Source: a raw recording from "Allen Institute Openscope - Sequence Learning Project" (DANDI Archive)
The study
Head-fixed mice on a running wheel passively watch three 2 s natural movie clips (A, B, C) while two-photon microscopy images four visual cortical areas at two depths each. It asks whether cortical neurons come to predict a learned sequence, and whether this is common to several areas.

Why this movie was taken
It is one of many recordings, not chosen for what it shows. It is from a random-order session with no earlier A-B-C training on record, 3 min in. Awake female mouse 688426 (141 days; Cux2-CreERT2;Camk2a-tTA;Ai93 GCaMP6f); anteromedial visual cortex (AM), 189 µm deep. GCaMP6f in upper-layer excitatory neurons brightens when a cell fires. Left: fluorescence, fixed contrast. Right: same field, dF/F against each pixel's median in this clip, black 0% to white +34%; flickering speckle is noise. 142 frames, about 0.42 s apart (4 raw frames averaged), 0-59.32 s; 1.21 µm pixels. Single plane, motion-corrected, cropped, shrunk and smoothed, so brief or fine signals are blunted. Onsets (s): grey -1.2, 0.8, 18.8, 26.8, 32.9, 36.9, 46.9; A 2.8, 6.8, 28.8, 30.8, 52.9; B 10.8, 14.8, 16.8, 22.8, 24.8, 34.9, 38.9, 40.9, 44.9, 50.9, 58.9; C 4.8, 8.8, 12.8, 20.8, 42.9, 48.9, 54.9, 56.9. Recorded running speed: 0 throughout.

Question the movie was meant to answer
Which cells, if any, change fluorescence, when, and is there any relation to the clips or grey screen?

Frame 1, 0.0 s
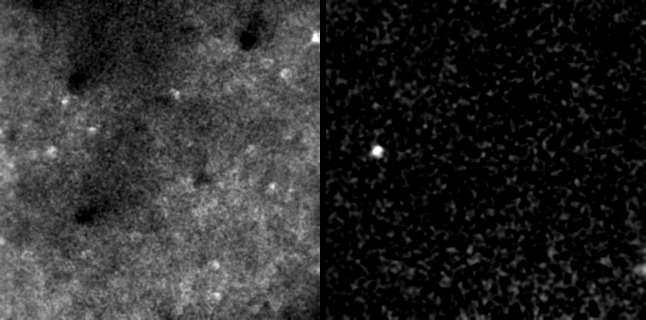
This is layer 2/3 of the anteromedial visual cortex, a higher visual area where excitatory pyramidal neurons combine input from primary visual cortex with feedback and with signals about behavioural state. When a neuron spikes, calcium enters through voltage-gated channels, binds GCaMP6f and brightens the cell, then fades over several hundred milliseconds as calcium is cleared. Upper-layer pyramidal cells generally fire sparsely, held down by local inhibition. The experiment asks whether particular cells follow particular clips; with no A-B-C training on record and a random order, any locking here would more simply reflect visual drive than a learned sequence.

The mouse is stationary and has been viewing grey for 1.2 s. Most of the population is quiet: small bright somata stand out in the fluorescence against diffuse neuropil, yet nearly all are at baseline in dF/F, including the very bright one at the field's edge, whose brightness probably reflects high resting signal or expression. The dark gaps are probably blood vessels and their shadows. One compact soma is strongly elevated, and a weaker source sits at the opposite margin. Their rise precedes the movie, so they could be firing spontaneously, responding to grey onset, or still decaying from earlier activity.

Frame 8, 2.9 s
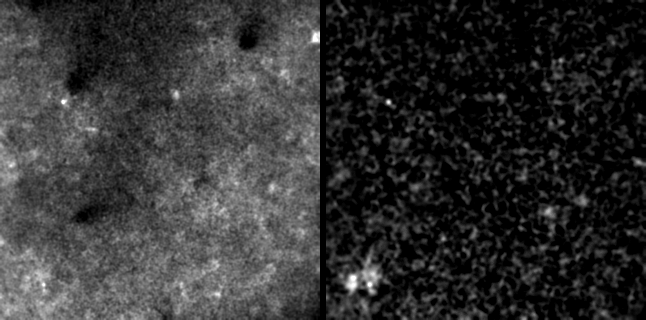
Single cells and small groups are taking turns firing while the rest of the population stays near baseline. The soma active at the start is as bright or brighter at 0.4 s, so it was probably still spiking rather than only decaying. It weakens by 0.8 s and is gone by 1.7 s, as calcium is cleared. Another soma brightens briefly at 0.4 s. During the continuing grey, a soma in the lower far corner flares by about 40% at 1.3 s and is weakly raised again at 2.1 s, and a different one flares at 2.5 s and is fading by 2.9 s. Each fits a short burst and GCaMP6f's fast decay.

The strongest signal is now a cluster in the opposite lower corner, with two compact bright spots, a diffuse halo and a thin streak. It probably includes dendrites or neighbouring neuropil as well as one or more somata. Its first spot was already glowing at 2.5 s, before clip A began at 2.8 s, so its start cannot be a response to A. Early visual drive might add to its growth, but the timing is too tight to tell.

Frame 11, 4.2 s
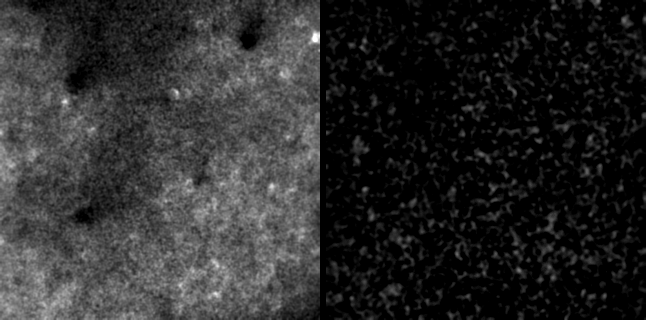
The local cluster switches off during clip A, and no cell takes its place. Its diffuse halo and streak have largely gone by 3.4 s, leaving a dim patch at the first spot and a weaker one farther toward the margin. Both are near baseline by 3.8 s, which fits a short burst that ended around A's onset, with calcium then cleared and GCaMP6f unbinding. The small soma or process beside the dark gap also fades after 2.9 s.

By 4.2 s, 1.4 s into clip A, the population is quieter than during the grey screen, so this first A has so far evoked no obvious shared or sustained response. The clip may drive few neurons here, or only weak firing lost in the noise. One presentation cannot establish suppression by the clip. The resting structure of the tissue is unchanged through these frames, so the cluster's rise and fall probably reflect calcium rather than a move of the imaging plane.

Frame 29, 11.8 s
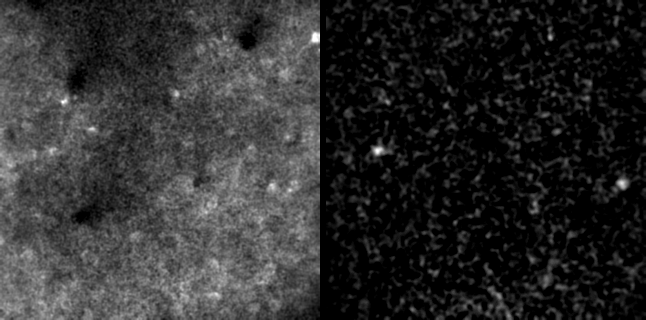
Activity passes between separate pyramidal cells as the clips change, with no shared population response. Late in the first A, at 4.6 s, a soma in one upper corner brightens by more than 50% for a single frame, ending the quiet. During the first C, a soma beside the upper vessel begins to rise at 5.5 s and is strong from 5.9 to 6.7 s. It is at baseline by 7.6 s, fires again late in the second A at 8.4 s, and is strongest at 9.7 s, 0.9 s into the second C. Near the far corner, another soma peaks at 8.0 s, 1.2 s into the second A; its ring shape fits GCaMP6f filling the cytoplasm around a dark nucleus. A soma at the field's edge is raised from 8.4 to 9.3 s, so it began before C. By 11.8 s, 1.0 s into the first B, two distant somata are active, one of them the cell that was firing in grey at 0 s.

Repeats give mixed evidence of clip locking. The cell beside the vessel fires in both Cs, about 1 s in, but also in A, and the ring-shaped cell barely rose above noise in the first A. Variable visual drive or spontaneous firing could explain this.

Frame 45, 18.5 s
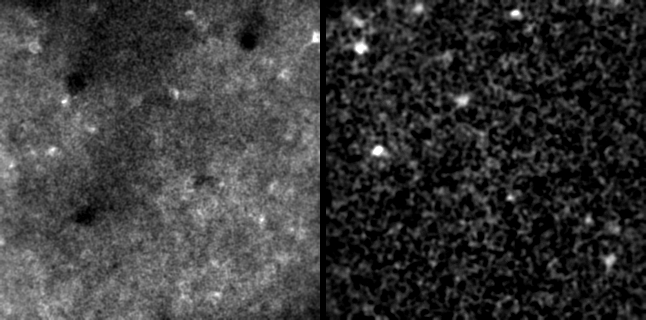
The population passes from one strongly active cell through near silence, then recruits several cells at once. The strongest bursts come from a pyramidal cell near the top edge, across the upper vessel from the cell active in the earlier Cs. It is at baseline at 12.6 s, up by about 70% at 13.0 s, just after C begins, and has mostly decayed by 13.9 s. It is at baseline again at 14.7 s and up by more than 80% at 15.1 and 15.6 s, 0.3-0.8 s into B. Both rises start within about 0.4 s of a clip change, which suggests a response to what appears then. The cell is silent throughout the next B, at 16.8-18.8 s, so the drive is not obligatory; adaptation to an immediate repeat is one guess. Calcium also fills thin processes, probably proximal dendrites loaded by back-propagating spikes. A central soma fires late in C, at 14.3 s, and again with the top-edge cell at 15.1 s.

At 18.5 s, late in B and just before grey, about ten separated somata are raised together over a brighter background. The tissue's resting structure is unchanged, and the brightening is uneven, strongest toward one upper corner, which fits shared input or an arousal change better than a focal shift. One of these somata also fired at 0 s in grey and at 11.8-12.2 s in B, so it is not specific to B.

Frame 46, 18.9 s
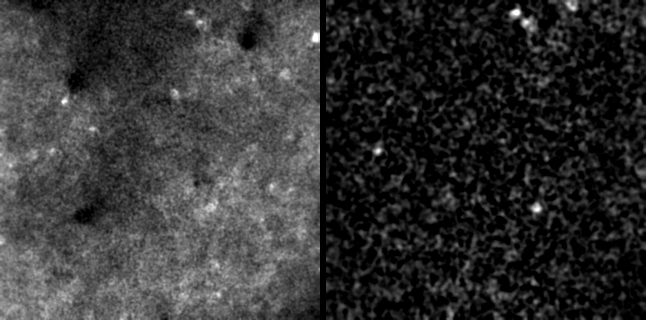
The synchronous activity collapses within one 0.42 s step, as expected if the cells fired one brief, aligned burst that has ended. The ring-shaped soma near the upper corner goes from the top of the dF/F scale to noise, and the central soma and the one in the lower far corner vanish with it, while the soma on the vessel side falls by about half. These cells keep only about a tenth to a third of their signal. That is quick, but a few hundred milliseconds is enough for GCaMP6f to lose most of its signal after few spikes. The tissue's resting structure does not change, so the imaging plane probably stayed put and the group event was real firing.

Not every cell follows: one soma near the top edge stays bright and probably kept spiking, its neighbour, the strongly bursting cell of 13.0 and 15.1 s, begins to rise, and two others appear, one deeper in the field and one near the top margin. Grey began only 0.1 s earlier, too little time to credit it confidently with either the losses or the gains.

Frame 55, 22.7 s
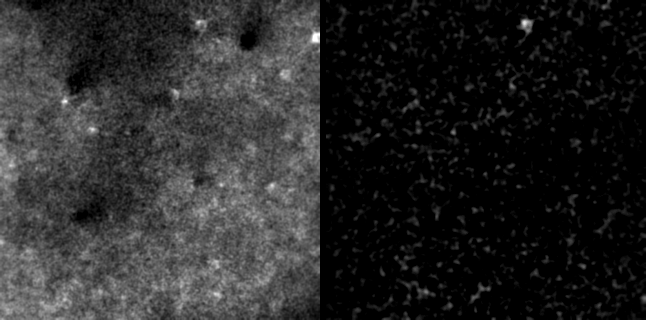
The grey screen brings a gradual quieting, and one pyramidal cell then becomes active again during C. The pair of somata near the top edge stays bright 0.6 s into grey and is near baseline by 20.2 s. The deeper soma dims stepwise over the same period, as expected when calcium is cleared after a burst. Two other sources appear briefly: an elongated one near the far edge at 19.4 s and a streak at the side margin at 20.2 s, probably dendrites or partly cut somata.

Of the top pair, only the second cell returns, and it is the one that burst at 13.0 and 15.1 s. It is weakly raised at 21.0 and 21.5 s, early in C, absent at 21.9 s, and then fires strongly at 22.3 s, 1.5 s into C. By 22.7 s its calcium is already falling, with a thin process still visible, probably a dendrite. Two separate bursts explain the gap. Because the cell also fired in B and through early grey, it is not selective for C. The rest of the population stays quiet.

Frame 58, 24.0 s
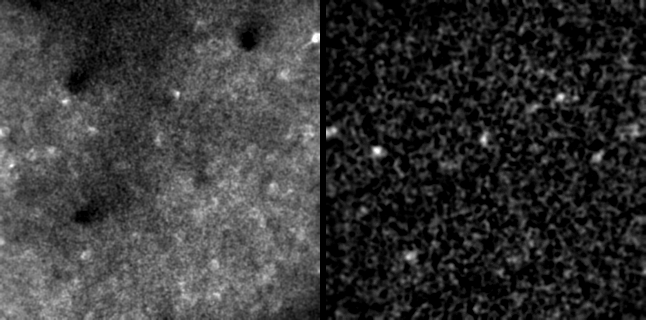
The pyramidal cell near the top edge fires again as clip B replaces C, and activity then passes to several scattered cells. Its calcium had been falling at 22.7 s, late in C, but it turns upward at 23.1 s, 0.3 s into B, and is higher still at 23.6 s. This is a second burst, at the same point in the clip as its burst in B at 15.1-15.6 s. B drive is therefore plausible, although the cell also fired late in C. A ring-shaped soma in the lower field jumps from noise to the top of the scale at 23.6 s, then is weak at 24.0 s, as expected for a short burst followed by calcium clearance.

By 24.0 s, 1.2 s into B, the side-field soma seen firing at 0, 11.8 and 18.5 s has brightened over two steps, and a few others are modestly raised over a brighter background. The top-edge cell falls to baseline in the same step, which a finished burst and GCaMP6f's fast decay can explain. The background rises by about 3% almost evenly across the field, so more active neuropil is possible but a small brightness change cannot be excluded. Weak shared input late in B is also possible.

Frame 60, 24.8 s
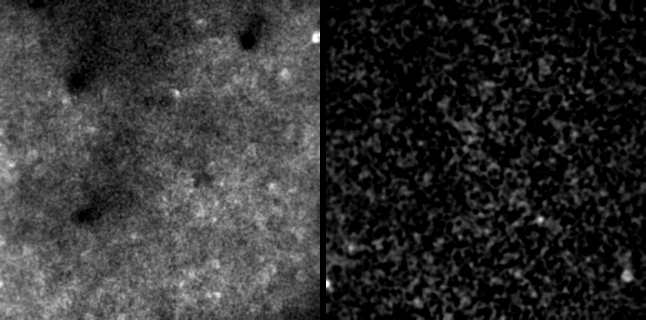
The modest group activity late in clip B breaks up, leaving the population nearly silent. The side-field soma falls from bright to a faint patch at 24.4 s and is gone by 24.8 s, a stepwise loss that fits a short burst followed by calcium clearance. The central soma and the others raised with it drop to noise within one step, and the lower-field ring-shaped soma completes its fade. This shared loss lends little support to sustained B drive. The small bright soma beside the upper vessel dims too, but the rest of the tissue's resting structure holds, so that is more likely a local change than a move of the plane.

Different sources appear meanwhile. Two at the lower margin flare only at 24.4 s; by 24.8 s a soma near the far lower corner, one at the opposite edge and a small central spot are raised. These are probably brief, separate events. The second B is only now starting, so it is unlikely to have caused them.

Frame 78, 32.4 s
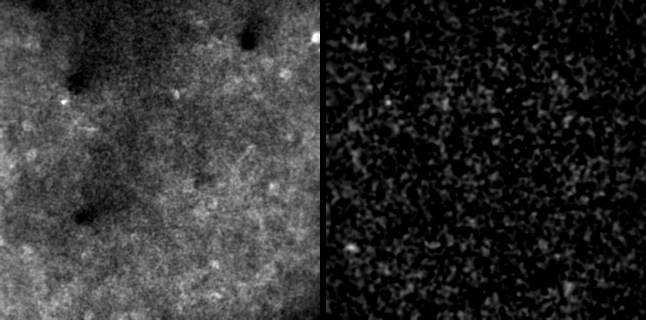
Firing keeps moving among a few separate pyramidal cells, in clips and grey alike. In the B that began at 24.8 s, the top-edge cell bursts again: it is near baseline at clip onset, up by 40% at 25.2 s, 0.4 s in, and decays over the next second. It has now fired early in three of five Bs. A side-field soma rises in the same frame and stays up to 26.1 s. In grey both are back to baseline, and several others take over: a central cell is raised from 27.3 to 29.0 s, peaking at 28.2 s, longer than a brief burst should outlast GCaMP6f decay, so it fired repeatedly. The side-field soma active at 0 s fires at 27.8 s, and lower-field cells join at 28.2 s. A cell at the margin rises just before A, too early to be driven by A.

The two consecutive A clips draw only weak, different sources: a few at 29.9 s, the top-edge cell faintly at 30.7 s, a cell at the side margin at 31.6 s, and one lower side-field soma at 32.4 s, which was also faintly raised at 24.8 s as B began. This suggests no shared A response.

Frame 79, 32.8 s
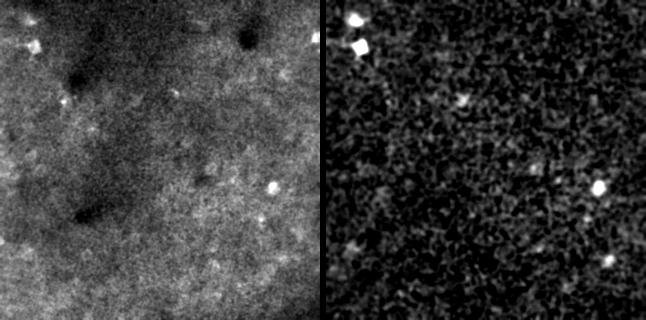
About ten separated pyramidal cells become active together as the second consecutive A ends, breaking the near silence of 32.4 s. Two neighbouring somata in the upper corner brighten by about 55% and 75%, and one in the opposite side field, one further down that side and a central one rise by about 30%. Four of them, the corner pair, the central soma and the one in the lower far corner, were also in the group at 18.5 s, so this looks like a recurring set of co-active cells. Groups of layer 2/3 cells that fire together spontaneously and on visual stimulation are known in mouse visual cortex (PMC8376248). The resting structure of the tissue is unchanged and the background rises unevenly, most around the corner pair, so real firing is likelier than cells moving into focus.

Both group events fall within about 0.3 s before a grey screen. Grey onset at 32.9 s is so close that, with signals averaged over 0.4 s, it is hard to exclude, but late-A drive or spontaneous or arousal-related input fits as well. The brighter corner cell also fired alone late in the first A, yet almost nothing was raised at 31.1 s, just after the preceding A ended. The lower side-field soma active at 32.4 s fades to a dim patch.

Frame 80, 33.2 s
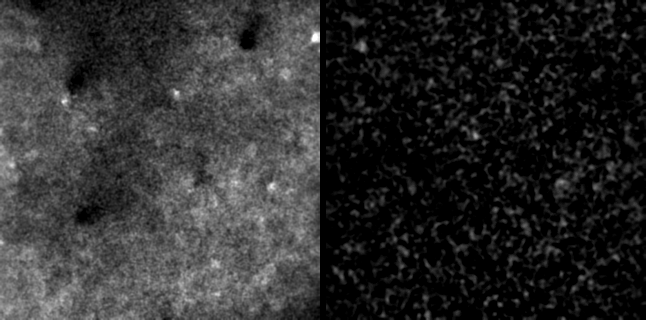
The synchronous activity collapses in one step, leaving the population near silence 0.3 s into grey. The side-field soma and the cell further down that side fall from bright to noise, and the upper-corner pair keeps only a fifth or less of its signal. This fits one brief, aligned burst followed by calcium clearance and GCaMP6f unbinding, with the corner traces as the residue of the most strongly loaded cells.

The resting structure of the tissue is the same before, during and after the event, which argues against a focal shift and supports shared input to these cells. The dF/F background falls too, as expected if the surrounding neuropil was briefly active with them. The loss resembles that at 18.9 s, also just after grey onset, but the bursts themselves were brief and began before or around the change, so two such coincidences do not show that grey silences these cells.

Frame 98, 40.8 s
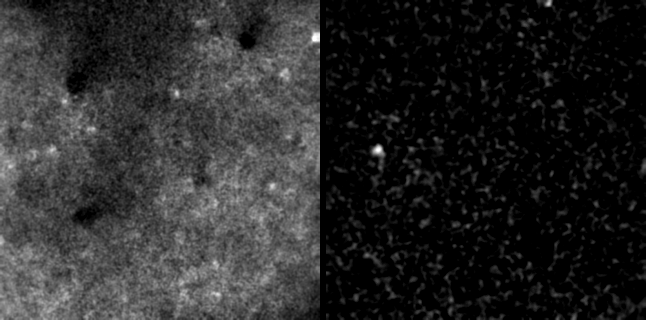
Firing stays sparse, but the pyramidal cell near the top edge bursts at the start of both presentations of B. It goes from baseline to about 80% at 35.3 s, 0.4 s into the first B, and has mostly decayed by 36.2 s. It is at baseline throughout the intervening grey, then rises by about 40% at 39.1 and 39.5 s, 0.2-0.6 s into the second B, and is quiet again by 40.8 s. It is the same soma that fired at 15.1, 23.1-23.6 and 25.2 s, so it has now responded early in five of seven Bs, which makes B drive likely. It is not exclusive to B, because it also fired at 13.0 and 22.3 s in C and weakly in grey.

Its companions repeat less well. One neighbour deeper in the field is raised at 35.8 s and only faintly at 39.5 s. A lower side-field cell was already active from 34.1 s, before B, with other lower-field cells that had also been active in the grey at 28.2 s. In the second grey a central soma fires at 37.9 s. By 40.8 s the side-field soma seen at 0 s fires again, with a thin process, probably a dendrite; its earlier bursts came in grey, B and C, so it follows no clip.

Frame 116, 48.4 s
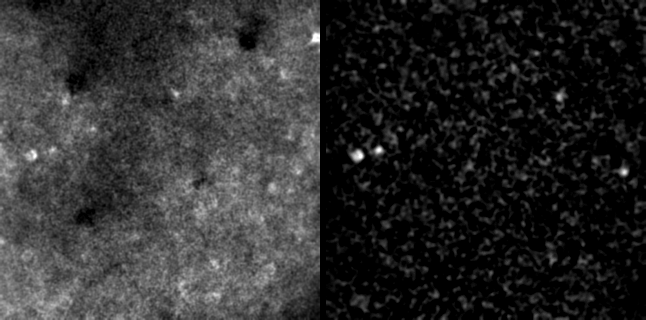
The population is almost silent through a B and into a C, then several pyramidal cells fire together in the next B, and activity continues through grey in a partly different set. This B follows another B directly, and the top-edge cell stays silent in it, as it did in the repeated B at 16.8 s. The silence breaks at 43.8 s, 0.9 s into C, when a soma at the side margin jumps by nearly 50%, with the side-field soma of 0 s, and is back at baseline one step later.

In the next B the top-edge cell begins to rise at 45.0 s and reaches more than 80% at 45.4 s, 0.5 s in, its sixth early response in nine Bs. The cell beside the upper vessel, active earlier in C and A, turns on at the same moment and stays strong until 47.1 s, and a side-margin soma joins for two frames. By 45.9 s a neighbour beside the vessel and a soma on the opposite side are raised as well. At 47.1 s, 0.2 s into grey, the vessel cell is still up, and a neighbour has replaced the top-edge cell. The opposite soma, down at 47.1 s, is bright again 1.5 s into grey, beside the side-field soma of 0 s. So the top-edge cell tracks B, while the others fire in grey or other clips too and spontaneous firing fits them.

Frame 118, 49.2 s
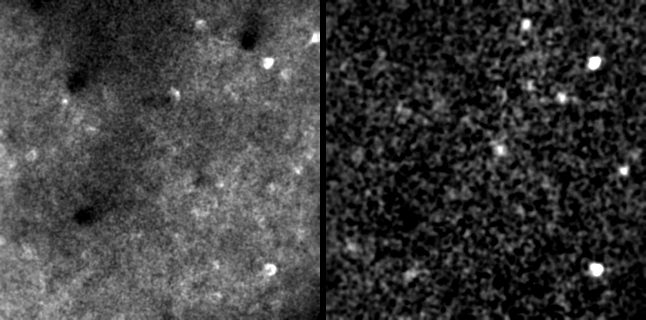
Several separate pyramidal cells light up together as grey gives way to C, while those active in grey mostly fall silent. The neighbouring side-field pair fades in order, one cell to noise by 48.8 s and the brighter one over two steps, as expected of calcium clearance. On the opposite side, a soma rises only at 48.8 s, before C, and is faint by 49.2 s, while its neighbour stays raised throughout and is stronger at 49.2 s, so C did not start its activity.

At 49.2 s, 0.3 s into C, the upper-corner cell active in the preceding B and a ring-shaped soma in the lower far corner jump from noise to the top of the scale, with weaker central, upper-field and top-edge cells. The dF/F background also rises by about 4%. These are different cells from the groups at 18.5 and 32.8 s, so this is not the same ensemble returning. The timing allows a visual onset response; shared input is also possible. The tissue's resting structure is unchanged, so a focal shift is an unlikely cause.

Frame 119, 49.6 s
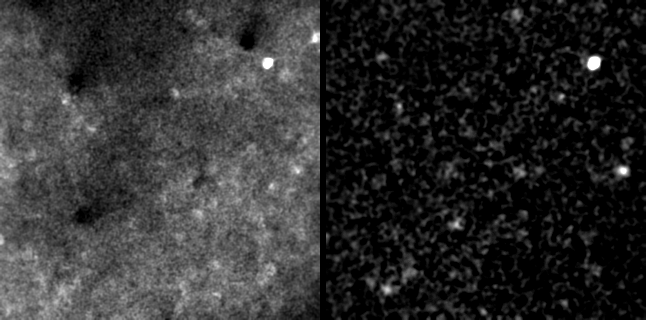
One pyramidal cell keeps firing into clip C while most of the group raised with it falls silent. The upper-corner soma is at least as bright at 49.6 s, 0.7 s into C, at about 60% above baseline. Calcium was probably still entering with continued spiking, since clearance alone would dim it.

The ring-shaped soma in the lower far corner drops from the top of the scale to near noise in one step, the central one is lost, and the top-edge and upper-field cells leave only faint traces. A lone burst can end as quickly: the side-margin cell of 43.8 s lost nearly 50% in one step with nothing else changing. The dF/F background falls while the tissue's resting structure holds, so a brief shared burst, possibly evoked by C's onset, has ended. The side-field soma raised before C persists. The upper-corner cell's burst could be C-driven, because the same cell fired in two earlier Cs, but it was silent in three others and also fired in A and B.

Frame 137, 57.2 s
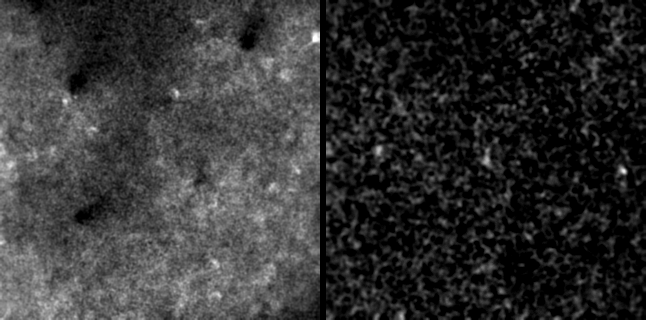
Clip B again recruits the top-edge pyramidal cell, and the population then sinks into quiet through A and C. The upper-corner cell, so strongly loaded 0.7 s into C, decays from 50.1 s and is near baseline by 50.9 s as calcium is cleared. The top-edge cell starts to rise as B begins, reaches about 65% at 51.3 s, 0.4 s in, and has mostly decayed by 52.2 s. This is its seventh early response in ten Bs. Three other somata rise with it at 51.3 s: the side-field cell and two nearer the centre, one of which also fired with it in the B at 35.8 s. A soma at the lower margin is bright only at 50.9 s.

A brings scattered, single events: the side-field cell and one at the opposite margin at 53.0 s, and a lower-field cell at 53.8 s. From 56.0 to 56.8 s, late in C, no cell is clearly raised, and at 56.0 s even the diffuse background falls by about 4% across the whole field, its lowest level so far. It rises again 0.3 s into the next C. Quieter then busier neuropil is possible, though a small brightness change would look similar. The side-field soma returns with a weak central streak and another faint soma. That cell has fired in grey, B, C and A, so its return does not establish C preference.

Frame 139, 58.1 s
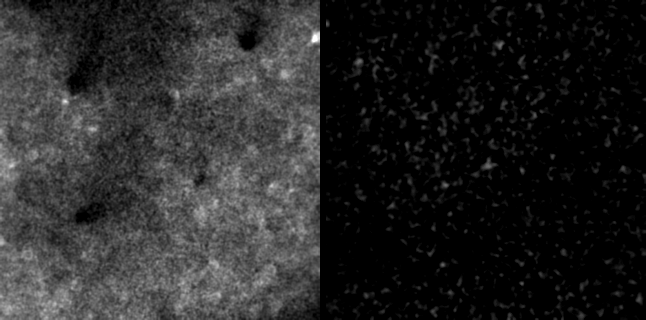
Two pyramidal cells fire briefly during C, then the whole population falls nearly silent. The weak central streak seen at 57.2 s becomes a compact soma at the top of the dF/F scale at 57.6 s, 0.7 s into C, and it also stands out in the fluorescence. It was therefore probably the start of a somatic burst, perhaps with a proximal dendrite. The soma on the opposite side, the one that fired at 0 s, strengthens at the same time, while the side-field cell fades as calcium is cleared, so these cells do not simply move together.

By 58.1 s, 1.2 s into C, the central cell leaves only a faint patch and the others are near noise. The diffuse background falls by about 2.5% across the field, as it did more deeply 1.1 s into the previous C. The resting structure of the tissue does not change, so a focal shift is unlikely; quieter neuropil or a small overall brightness change could explain it. Other Cs show little or no such drop, so two coincidences do not establish suppression by C.

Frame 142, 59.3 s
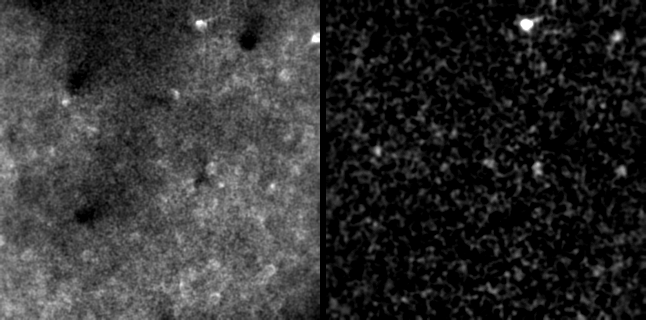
Firing moves again among scattered pyramidal cells as C gives way to B, ending with one strong burst near the top edge. The side-field soma that was active at 0 s flares at 58.5 s, late in C, reaches noise by 58.9 s and is weakly raised again at 59.3 s. A soma beside the central vessel stays modestly raised from 58.5 s, so B did not start its activity. A lower-margin source is clear only at 58.9 s.

By 59.3 s, 0.4 s into B, the top-edge cell jumps from noise to about 60% above baseline with a thin process, probably a calcium-loaded dendrite. It is the same soma that fired early in seven earlier Bs, so it has now responded in eight of eleven, always within the first second, and in none of the five As. Two of its three failures came when B directly followed B, which hints at adaptation, but it did respond to one such repeat. It also fired in some Cs and weakly in grey, so it prefers B rather than being exclusive to it. Overall, the minute shows sparse, variable firing in clips and grey, with this one cell reliably recruited by B.

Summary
Layer 2/3 pyramidal cells in AM combine input from other visual areas with feedback and state signals, and inhibition generally keeps their firing sparse. Spiking admits calcium, which GCaMP6f reports as a flash lasting several hundred milliseconds. In this stationary mouse, activity passed among a few separate cells while most of the population stayed near baseline. One soma was active in grey at 0 s, a local cluster peaked at 2.9 s, and single cells fired in turn from 4.6 to 12.2 s. A cell near the top edge burst repeatedly from 13.0 s to the end, by up to about 85%. About ten cells rose together at 18.5, 32.8 and 49.2 s and mostly collapsed within one step. The resting structure of the tissue did not change in those frames, so they were probably brief shared bursts rather than focal shifts. Another group rose with the top-edge cell at 45.0-45.9 s. An upper-corner cell kept spiking at 49.6 s while its companions faded. The field was quietest at 56.0-56.8 s, and the top-edge cell fired again at 59.3 s.

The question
Individual cells clearly change fluorescence, and one is related to a clip. The top-edge cell rises within the first second of B in eight of eleven presentations (from 14.8, 22.8, 24.8, 34.9, 38.9, 44.9, 50.9 and 58.9 s), usually peaking 0.3-0.8 s in. In the same window it rises in none of five As, three of eight Cs (strongly only at 13.0 s) and one of six greys, weakly. Shuffling the clip labels gives so strong a B bias less than once in a thousand times, and only four cells fired often enough to test. B drive is therefore likely, though the cell also fires late in C at 22.3 s and weakly late in A at 30.7 s, so it prefers B without being exclusive. No other cell is convincingly locked: the side-field soma of 0 s fires at least a dozen times across grey and all clips, and the upper-corner cell fires in C, A and B. No clip evokes a response shared by most cells, and grey does not silence the population. Weak tuning in other cells remains possible with so few repeats, and sequence learning cannot be tested here.

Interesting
1. The top-edge cell fails in only three Bs, and two of them (16.8 and 40.9 s) directly follow another B. Adaptation to an immediate repeat could explain this, but it responded to a third such repeat at 24.8 s, so confidence is low. Comparing first and repeated Bs across the whole session would test it, with pupil and eye position to separate gaze and arousal.

2. Four of the cells in the group at 18.5 s fire together again at 32.8 s, both times just before or around grey onset, while the group at 49.2 s is made of different cells. Recurring ensembles of layer 2/3 cells are known in mouse visual cortex (PMC8376248). I am fairly confident that the cells really fired together, but not of what drove them: grey onset falls close to both, yet three other grey onsets drew no such group. Averaging around every grey onset in the session would tell.

3. Thin processes light up beside strongly active somata (13.0, 15.1, 35.3 and 59.3 s). They are probably dendrites loaded by back-propagating spikes, although local dendritic events or another cell's neurite could look alike. Confidence is moderate. Faster, higher-magnification imaging of sparsely labelled cells could show whether soma or process rises first.

